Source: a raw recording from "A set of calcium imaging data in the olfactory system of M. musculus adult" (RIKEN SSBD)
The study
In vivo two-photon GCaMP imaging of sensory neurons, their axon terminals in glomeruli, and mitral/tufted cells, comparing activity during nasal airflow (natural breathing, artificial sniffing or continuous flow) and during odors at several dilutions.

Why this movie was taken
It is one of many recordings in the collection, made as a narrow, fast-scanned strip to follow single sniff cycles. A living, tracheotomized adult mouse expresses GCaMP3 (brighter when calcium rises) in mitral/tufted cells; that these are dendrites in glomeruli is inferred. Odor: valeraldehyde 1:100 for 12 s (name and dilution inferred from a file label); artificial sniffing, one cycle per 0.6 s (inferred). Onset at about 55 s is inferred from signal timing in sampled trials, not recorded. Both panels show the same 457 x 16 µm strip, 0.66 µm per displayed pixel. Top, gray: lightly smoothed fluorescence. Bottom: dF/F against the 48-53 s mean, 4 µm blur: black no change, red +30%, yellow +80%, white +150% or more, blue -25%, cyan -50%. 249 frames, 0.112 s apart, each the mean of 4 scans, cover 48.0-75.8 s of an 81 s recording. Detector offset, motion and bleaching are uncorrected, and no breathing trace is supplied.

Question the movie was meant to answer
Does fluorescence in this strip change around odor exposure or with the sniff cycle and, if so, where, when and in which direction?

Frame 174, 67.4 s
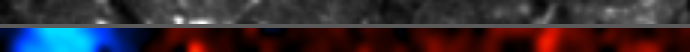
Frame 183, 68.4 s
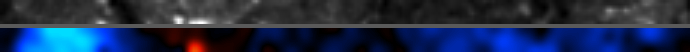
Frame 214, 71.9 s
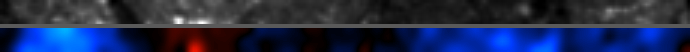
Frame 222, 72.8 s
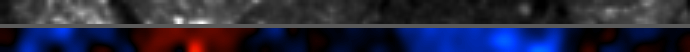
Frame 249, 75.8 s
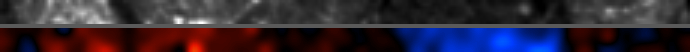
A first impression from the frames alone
The strongest odor response is followed by a long undershoot in which airflow no longer drives the glomerulus. Seen: after odor drive stops, this neuropil passes baseline at about 67.7 s, settles near -18% and shows almost no sniff ripple to the end of the movie, although airflow moved it by 4-5% before odor. The far end and the neuropil around the compact structures still follow airflow. Inference: the after-effect may be graded by previous odor drive, since the less excited far end and oblique-process neuropil regain small airflow swings at once. That would fit use-dependent adaptation or presynaptic inhibition of the sensory input shared by odor and airflow. A local focus change could lower the level but should not selectively remove the rhythm.

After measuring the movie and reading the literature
After strong odor, a glomerulus barely follows airflow
In one strongly odor-excited patch of a mouse olfactory bulb, the small signal that normally follows each puff of nasal air drops to about a tenth to a fifth as soon as the odor stops and stays low for at least 8 seconds, while neighbouring patches keep following the air.

What cannot be tested comes first: this is one strongly driven glomerulus in one animal, seen in four trials, with no sensory-axon recording, no other dose and no structural channel. The source of the effect is therefore open.

Before odor, the strip brightens with each artificial sniff, at 1.67 Hz. In the glomerulus that later responds most strongly to valeraldehyde this ripple is 3-5% of resting fluorescence. Odor raises the level by about 85% early, and the patch still ripples by 11-13% in the last seconds of odor.

When odor ends, the level falls through baseline at about 67.6 s and settles at -15 to -23% in the main movie. The ripple drops to 9, 10, 22 and 11% of its earlier size in the four trials, in all 19 of 19 columns across the patch. In one trial a residual ripple at about the right phase stands above all off-frequency values, so this is near-loss, not always silence. It is already low while the level passes zero. An added 3.5% rhythm would have been detected. The far end keeps 64-71% and the region around the compact structures gains ripple, so airflow continued. Averaging and blur act equally before and after; the gray panel agrees.

Level and rhythm change together. With the shared baseline removed, the fraction of ripple lost predicts the level lost across five regions (r=0.998; 0.997 without this glomerulus), including the one that gained both. The bright glomerulus repeats the coupling as it falls silent and recovers, in four of four trials. Small changes give unstable ratios. The simplest reading is that the undershoot is the missing airflow-driven part of the resting signal. Cause is not shown: sensory adaptation, a raised threshold and bulb inhibition all fit. Because odor sniffs were followed until the end, depleted release is unlikely. GCaMP3 could hide a small rhythm, and a small focus change could add to the level.

The reader's grading by odor drive is only partly right: regions with similar drive undershoot differently, and the undershoot nearly halves over trials at constant drive.

The nearest paper opened, PMC4585128, places glomerular habituation to odor at the periphery; another ties resting glomerular activity to airflow. What remains is airflow-response loss from odor offset, sniff by sniff. The probable source, Iwata et al. 2017, could not be read and may plot these trials. Sensory-axon recordings with the same odor, weaker doses and 30-60 s after odor would decide.

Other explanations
1) Focus or drift, about 5%. For: post-odor pattern correlation in the lead falls to 0.87-0.95 with shifts up to one 3x-enlarged pixel; the quiet region's bright spots change. Against: 4 of 4 trials at odor end, limited to one glomerulus, neighbours keep ripple. May add to the level; no structural channel to exclude it.
2) GCaMP3 insensitive at low calcium, about 10% as main cause. For: floor-like level. Against: ripple already low as dF/F passes zero. A small hidden rhythm is not excluded.
3) Clipping or display, under 2%: zero pixels 0-0.02%.
4) Averaging, blur or excerpting: 4-scan averaging and 4 um blur act equally before and after, and the gray panel agrees, so they could not create the loss. Blur may bring neighbour ripple into the lead and process, which could explain the residual. The excerpt hides recovery after 75.8 s; the offset makes the percentages approximate.
5) Weaker airflow, under 5%: quiet-region ripple rises in 4 of 4. Residual odor keeping receptors adapted is an open variant of the main explanation.
6) Reader's grading by prior drive: partly supported. For: retained ripple falls with odor drive across columns (rho -0.64 to -0.78), mostly lead versus the rest. Against: far end and oblique neuropil had similar drive (24-29 vs 23-28%) but -7 to -12% vs -0.1 to -3.2%; lead undershoot shrank from -15.0 to -8.3% at constant drive (63-67%).

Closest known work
Nearest, PMC4585128 (opened, passages read): GCaMP2 glomeruli respond less to odor after 30 s odor while nerve stimulation still works, pointing to peripheral adaptation. Same: response loss after odor with transmission intact. Left as new: the lost response is to airflow, seen sniff by sniff from odor offset, with the level falling in proportion.
PMC13116878 (opened): basal glomerular activity falls when a nostril is plugged; cites airflow responses in about 50% of glomeruli in sensory axons and 80% in mitral dendrites (Iwata 2017). Differs: 10-14 min after odor, not seconds.
PMC8474650 (opened): 438/500 output glomerular measurements returned to baseline after odor; 62/500 had complex dynamics, including off responses. No sniff ripple in the passages.
PMC7378796 (opened): sniff-locked calcium in sensory axons and mitral/tufted cells; no post-odor loss in the passages.
PMC5719977 (opened): mitral cells adapt to continuous odor; no airflow rhythm.
PMC11908152 (opened): excitation and suppression across output glomeruli; not post-odor.
PMC4672005, PMC6397952, PMC8127944 (opened): adaptation, concentration steps, plumes; none shows this in the passages read.

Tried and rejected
DF/F from the gray panel was not used for levels (display offset exaggerates dark tissue) but confirms the ripple loss. The pooled column correlation (r=0.93) was replaced by a scale-free five-region test, because columns are not independent and share F0. Complete silence is rejected as a general statement: movie 13 has a residual. Strict dependence on odor drive is rejected. Clipping, averaging and general airflow loss are rejected as main causes. Recovery time could not be measured. Ten searches found no report of airflow-rhythm loss after odor offset.

